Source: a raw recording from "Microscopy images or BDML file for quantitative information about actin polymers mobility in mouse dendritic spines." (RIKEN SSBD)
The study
The authors image cultured mouse hippocampal neurons before and after glutamate uncaging, a protocol for inducing structural long-term potentiation of dendritic spines, and ask how actin filaments affect the movement of large molecules inside spines.

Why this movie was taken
It is one short example series from a collection using different probes and treatments; here MNI-glutamate was uncaged repetitively. Single grey panel: EGFP5 (five EGFPs in tandem), a soluble probe filling the cytoplasm of dendrites and spines. Two-photon time-lapse; each frame is apparently a maximum projection, showing shape and brightness but not depth or diffusion. Field 26.4 µm wide, 0.034 µm per displayed pixel (enlarged 3x). There are 7 unevenly spaced frames; the archive lists only -20, -10, -1, +1, +15 and +30 min relative to uncaging, so exact frame times are unknown. Frames 1-3 are inferred to precede uncaging, and frame 4 to be about +1 min. The target spine is unmarked and pulse settings are unknown. Black edge strips are probably drift-correction padding. Lightly smoothed, fixed contrast, gamma 0.7, no bleach correction.

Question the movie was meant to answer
Does the shape, size or brightness of any spine or dendrite differ before and after uncaging, and if so where and for how long?

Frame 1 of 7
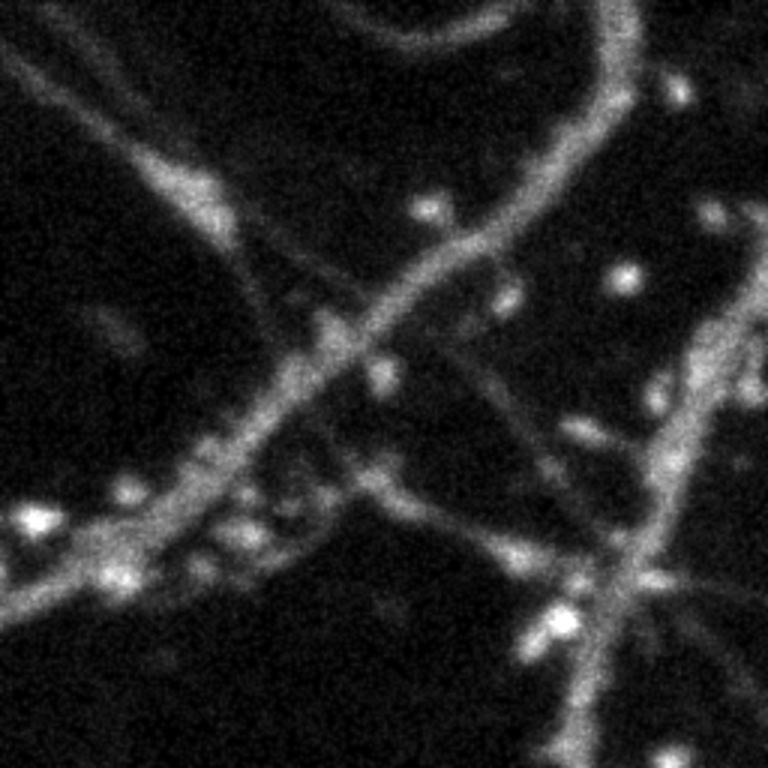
These hippocampal dendrites carry spines, small protrusions that usually each receive one excitatory synapse, and the neuron appears to be at rest, before any uncaging. Two thick spiny shafts cross the field, along with thinner processes whose swellings suggest axonal varicosities, though fine dendrites are possible. EGFP5 fills the cytoplasm, so brightness mostly reports how much accessible cytoplasm lies in the focal spot. Shafts and large heads are therefore bright, while many necks are too thin to see and their heads seem detached from the shaft. Head size and brightness already vary widely between spines, as expected where synapses differ in strength and history.

Inside a spine, branched actin supports the head and turns over continually. In other work, uncaged glutamate opens NMDA receptors; calcium entry activates CaMKII and Rho-family GTPases, and new actin polymerisation enlarges the head within a minute or so, with part of the growth lasting if potentiation is consolidated. A denser actin network could also hinder a probe as bulky as five linked EGFPs, but a single still cannot show mobility.

The shafts look continuous and free of pathological beading, consistent with healthy neurons. This single frame cannot establish stability; the next baseline frames must show how much spines fluctuate spontaneously.

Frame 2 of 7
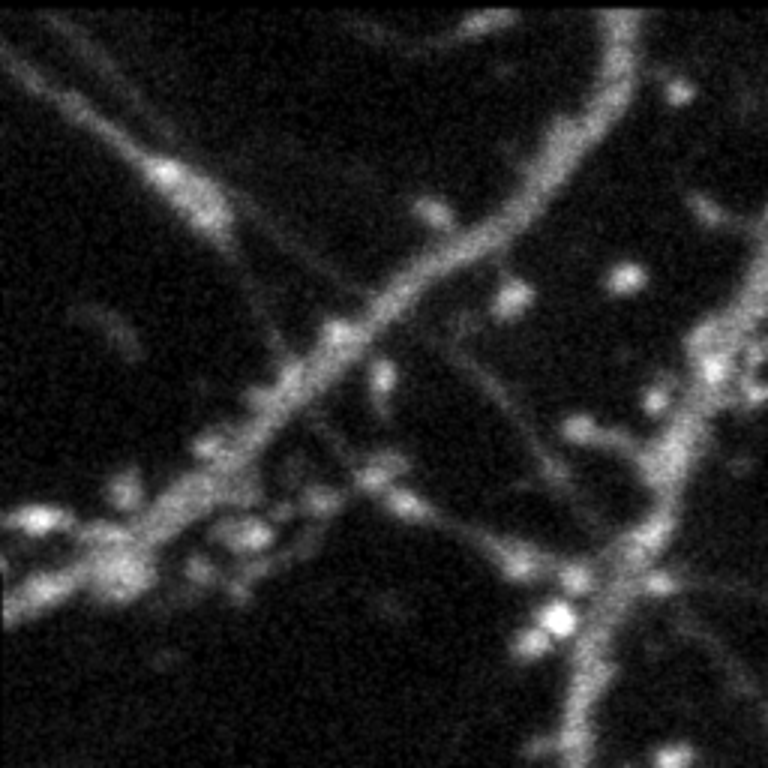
The spines are remodelling spontaneously while keeping their places, as expected if this is still baseline. On the right-hand dendrite, one spine goes from an elongated head on a barely visible neck to a rounder head on a clearly filled neck. Beside the upper part of the long diagonal dendrite, a spine on the lower side looks broader, while one on the other side looks narrower and dimmer. At the middle of the same dendrite, a compact lower head narrows and gains a faint tail as the bulge opposite brightens. With no shared direction of change, these look like local fluctuations rather than a response of the whole cell.

Continual actin assembly and disassembly probably pushes and relaxes each head and neck independently, as known from other work on resting spines. Slight tilting or a different focal depth could also reveal a neck or dim a head, so the clearer neck need not mean a wider one.

The main spines and both shafts persist, without beading. Growth after uncaging must therefore exceed these fluctuations, and preferably last, to count as a response.

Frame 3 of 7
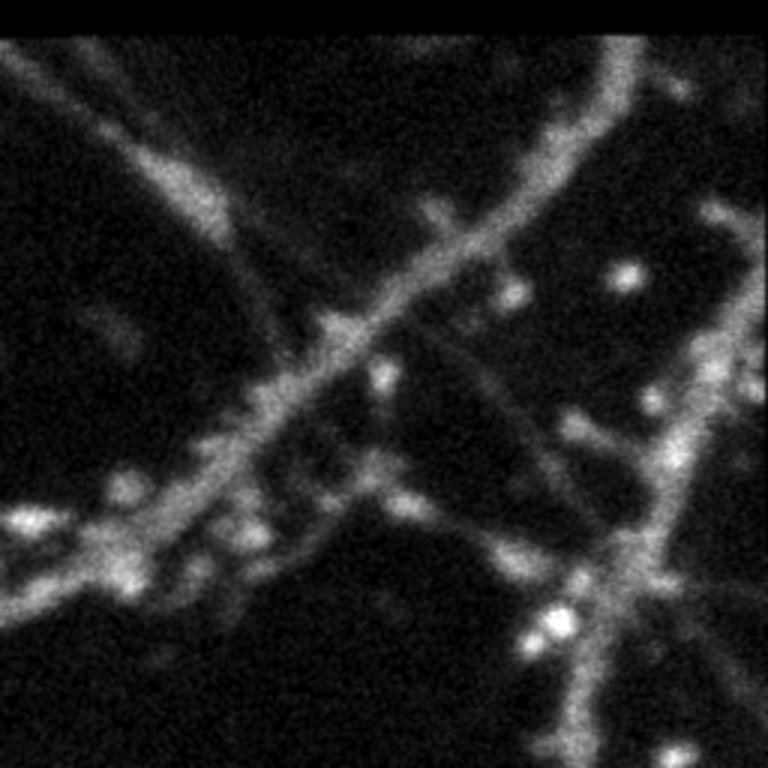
The neuron still appears to be at baseline, with spines continuing to change shape individually while the network keeps its layout. Near the lower end of the long dendrite, a large rounded bulge against the shaft has become narrower and more angular, with its signal gathered toward the outer tip. Just along the shaft, a neighbouring cluster now shows a separate lobe between the shaft and its brightest head. Elsewhere, one spine head beside the upper shaft has dimmed and stretched out, while a spine near the top of the right-hand dendrite has a more clearly filled neck.

These opposing changes fit local actin turnover reshaping each spine, although a small tilt or focus shift could redistribute EGFP5 signal in overlapping structures. The neck that became visible last time persists, and the isolated bright head is nearly unchanged, so spines differ in apparent stability.

No spine shows clear, isolated enlargement. Because the bulge changed this much before the inferred uncaging, a similar change there afterward would be weak evidence of potentiation.

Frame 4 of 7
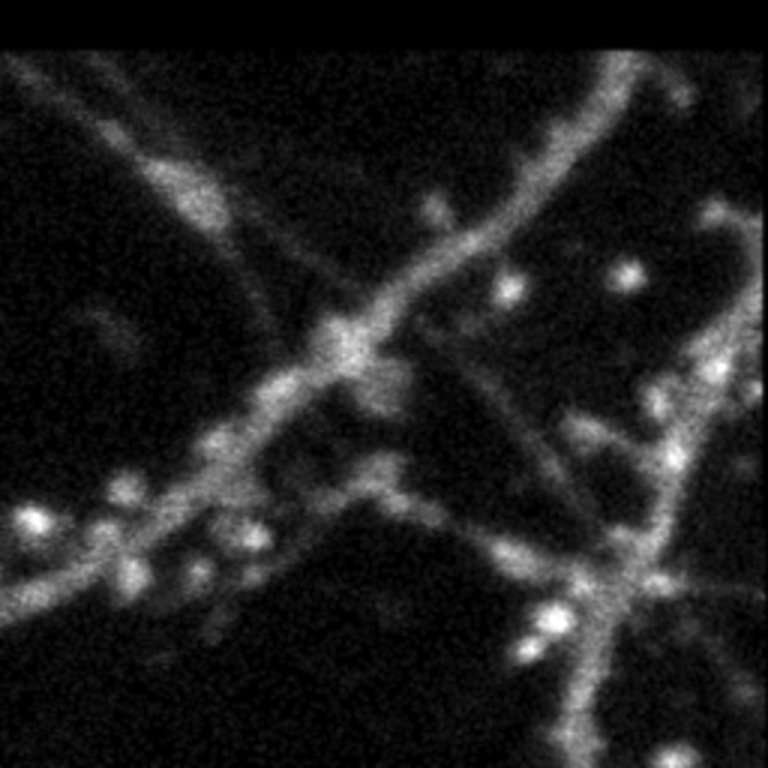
The spine just below the middle of the long dendrite has swollen sharply, the first change that looks like a response to uncaging. Its compact head has spread from about 0.8-0.9 µm to about 2 µm wide and now meets the dendrite. Opposite, the small angular bulge has rounded and broadened at its base, but reaches no farther outward; most of the added brightness lies over the shaft between the two. Isolated heads elsewhere barely change, so the whole neuron is not swelling. The lower spine is probably the stimulated one; whether glutamate also reached the bulge and shaft is unknown. Two bulges roughly 3 and 5 µm farther down the dendrite also brighten, the nearer one more clearly beyond its baseline.

In other work, calcium entry through NMDA receptors drives cofilin- and Arp2/3-dependent actin remodelling that expands heads this quickly (PMC6861208). The lower head's peak falls to roughly a third, yet total EGFP5 signal on its side of the shaft rises by about half. Cytoplasm has therefore probably entered a wider, thinner head, so bleaching alone cannot explain the dimming; slow entry or partial exclusion of bulky EGFP5 by new actin remains possible.

Smaller reshaping continues elsewhere, including along the lower dendrite, where tilt could contribute. Only later frames can show whether this enlargement lasts.

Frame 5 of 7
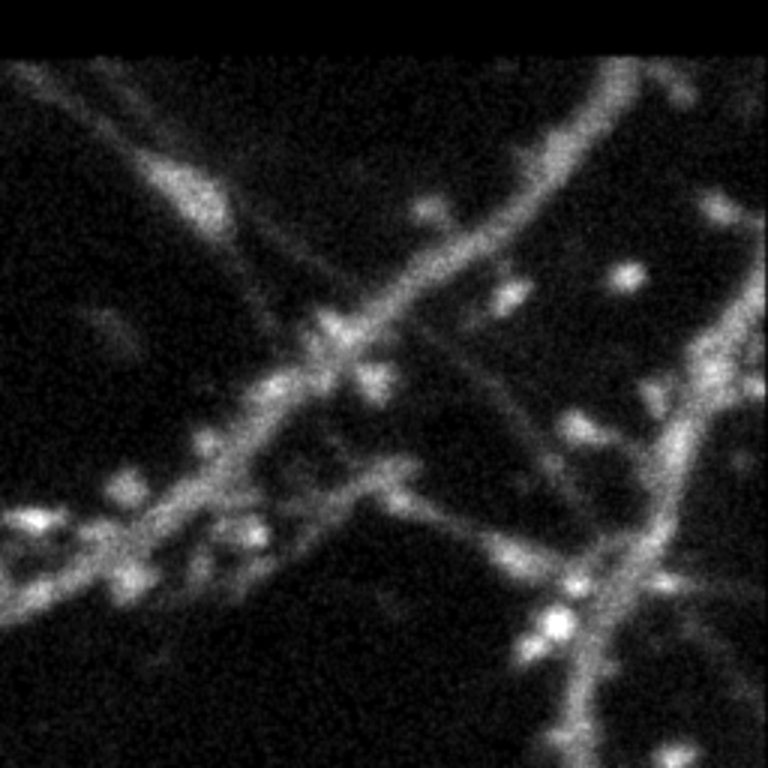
The swollen lower spine has partly shrunk back, so much of its first expansion was transient, but it has not returned fully to baseline. Its head has contracted from about 2 µm to about 1 µm wide and become angular and bright. It still holds roughly 40% more EGFP5 signal than its baseline average, and its link to the shaft is better filled than in any baseline frame. Opposite, the shaft and bulge resolve into a bright angular arm beside a fainter second lobe. Signal beyond the shaft there is now about 40-50% above baseline, so this side gains protruding cytoplasm as the lower head shrinks. A slight sideways bend of the shaft could add to this.

In other work, potentiated spines often swell quickly as actin is remodelled, then relax over minutes to a smaller, stabilised enlargement; cofilin binding to actin contributes (PMC6861208). The lower head's brightening fits cytoplasm gathering into a rounder shape, or delayed entry of bulky EGFP5. It argues against lasting probe loss as the cause of the earlier dimness, although replenishment after bleaching remains possible.

Elsewhere, heads stretch or become compact individually, with no shared swelling. One head on the right-hand dendrite gains about a third in signal, so a change of that size in a single spine is not proof of potentiation.

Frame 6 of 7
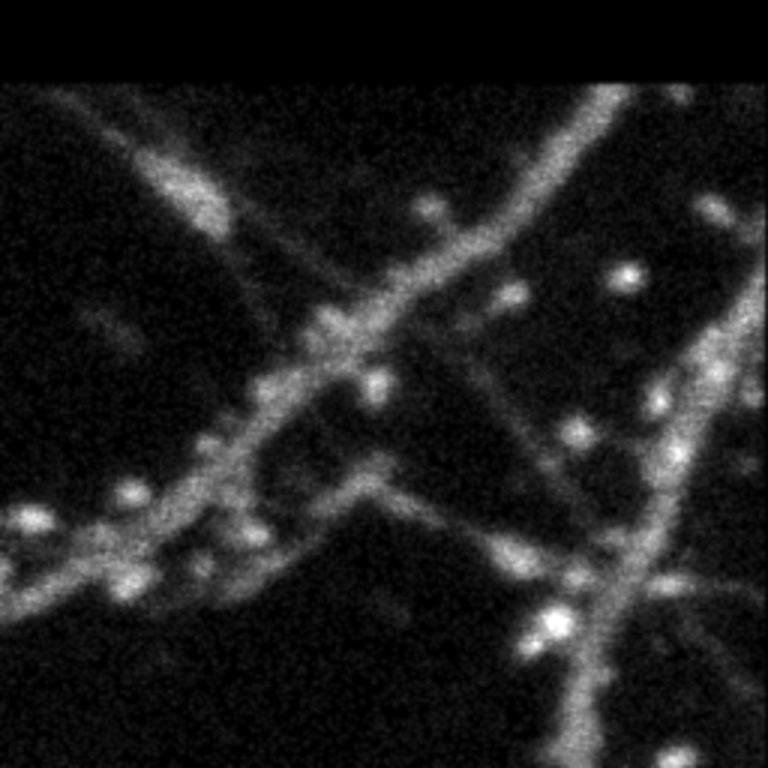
The lower spine continues to settle rather than regrow. Its head is slightly narrower and more compact, back within its baseline width, while a filled neck still links it to the shaft. Its EGFP5 signal has fallen too, but remains about 20% above the baseline average. The protrusion opposite has dimmed at its brightest point and softened into two blunt lobes, yet the signal projecting beyond the shaft there has not declined. The small stretch of dendrite holding both spines therefore still contains more signal than at baseline, which fits a partly retained gain. Potentiated spines in other work usually keep part of their growth for tens of minutes; for the lower head alone, however, this gain is close to ordinary fluctuation.

Spines away from the pair are also still remodelling. Near the lower end of the long dendrite, a broad, dim head becomes smaller and brighter; on the right-hand dendrite, one stretched head rounds up and its neck fades. Ongoing actin turnover probably drives these changes, though focus or tilt could contribute. Because a distant head also brightens as it compacts, the lower head's earlier brightening is weaker evidence for delayed EGFP5 entry. The shafts remain continuous, without beading.

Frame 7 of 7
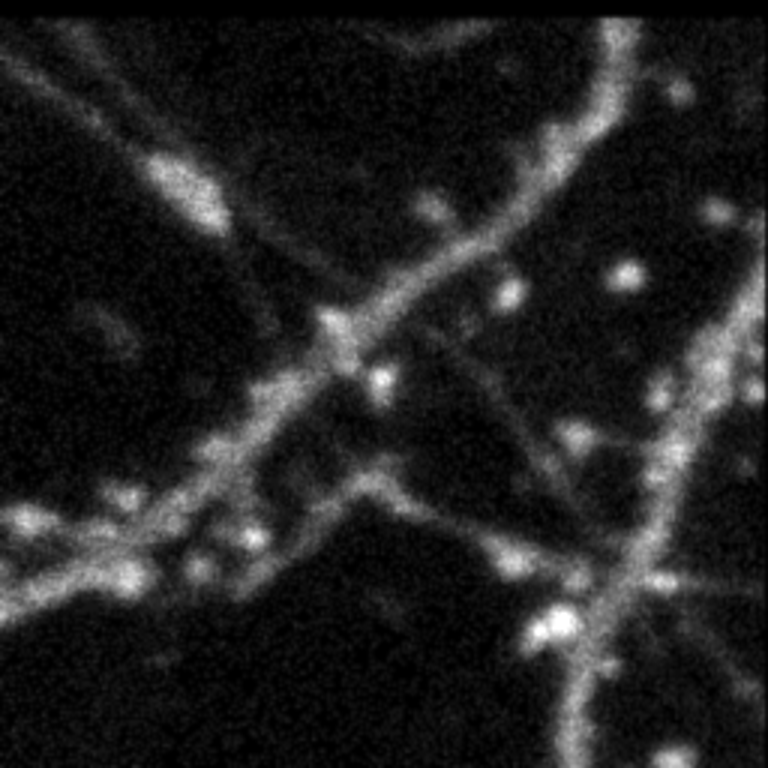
By the last frame the responding spines have returned to near-baseline width, but their stretch of dendrite still holds more EGFP5 signal than before uncaging. The lower head has narrowed into a bright tip with a short tail, and the bridge to the shaft has faded somewhat. Its peak is the brightest it has been, and its total signal is about a third above baseline. The two blunt lobes opposite have become one compact, bright projection, continuous with a band across the dendrite. That band could be a spine lying over the shaft, or part of the shaft itself; even so, signal projecting beyond the shaft stays above baseline. Across the patch holding both spines the signal is about 20-35% above baseline, while comparable spiny patches elsewhere stay within about 20%. A partly retained enlargement is therefore likely, although depth, tilt or shaft bending could contribute and no single head is decisive.

Distant spines still change shape strongly: a head near the lower end of the long dendrite flattens and dims, while another beside its upper shaft brightens. Low on the right-hand dendrite, a small protrusion stands out more distinctly. Local actin turnover probably drives this, though altered focus or tilt may contribute, since the upper shaft's outline also changes.

Across the movie, the likely response is rapid, local swelling that mostly relaxes but leaves a modest gain. EGFP5 brightness alone cannot show whether actin hindered its movement.

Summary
Dendritic spines are small synaptic compartments whose heads are held in shape by actin that turns over continually. EGFP5 fills their cytoplasm, so its signal reports shape and accessible volume. During the inferred baseline (frames 1-3; the archive lists -20 to -1 min), spines reshaped individually without moving from their places. In frame 4, inferred at about +1 min, the spine just below the middle of the long dendrite swelled from about 0.8-0.9 to 2 µm wide and met the shaft, while the bulge opposite rounded and the shaft between them brightened. In other work, calcium entry through NMDA receptors drives such growth by actin remodelling (PMC6861208). By frame 5 the lower head had shrunk to about 1 µm and the opposite side projected more cytoplasm; by frames 6-7 (exact times unknown; the listed series runs to +30 min) the lower head's width was back in its baseline range. The patch holding both spines nevertheless kept roughly 20-35% more signal than before. The shafts stayed continuous, without beading. The response therefore looks fast and local, mostly reversible in shape, with a probable modest gain that lasts to the end.

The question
The movie answers this partly. Yes, the middle of the long dendrite differs after the inferred uncaging. The lower spine is far wider in frame 4 than in frames 1-3, and its peak is dimmer although total signal on its side of the shaft rises by about half; the bulge opposite is rounder and the shaft between is brighter. Isolated heads elsewhere barely change in size, and neither shaft swells as a whole. The large expansion is mostly gone by frame 5, so it probably lasted minutes. A smaller gain persists: in frames 5-7 the lower head holds about 20-45% more signal than its baseline average, and the signal opposite also stays higher. Averaged over those frames, the whole patch is about 27% above baseline, while the largest rise in any other comparable patch is 13%. Single distant heads vary nearly as much as the lower head, so this gain is probable rather than certain. The duration cannot be stated precisely, because frame times are uncertain. The target is unmarked and there is no unstimulated control, so uncaging remains the likely, not proven, cause. In a companion EGFP movie from the same dataset, a spine shows a similar course: signal rises nearly threefold, then falls to slightly above baseline.

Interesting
1. The lower head dims as it widens in frame 4, then brightens as it shrinks. Since total signal rose as it dimmed, bleaching alone is unlikely; a flatter head, slow entry of bulky EGFP5 or exclusion by new actin could explain it. Confidence is low. Imaging with a small dye alongside EGFP5, and calibrated depth stacks, would separate these.

2. Two bulges farther along the same dendrite, roughly 3 and 5 µm from the pair, also look rounder and brighter in frame 4 than in frame 3. The nearer stays bright in frame 5 and subsides by frame 6; the farther is barely brighter than in frame 2. Glutamate or signals such as active Ras or RhoA, which reach about 10 and 5 µm in other work (PMC6861208), might have spread, though a focus change could round them too. Confidence is low. Uncaging a marked single spine, with and without NMDA-receptor block, would test this.

3. A small protrusion is visible on the lower right-hand dendrite in frames 5-7 and most distinct in frame 7; a broad bump is already present there in frame 2. It could be a new filopodium or spine, probably spontaneous, or an existing one tilting into view. Confidence is moderate that it becomes more distinct, low that it is new. Longer imaging with a postsynaptic marker and mock-uncaged controls would help.

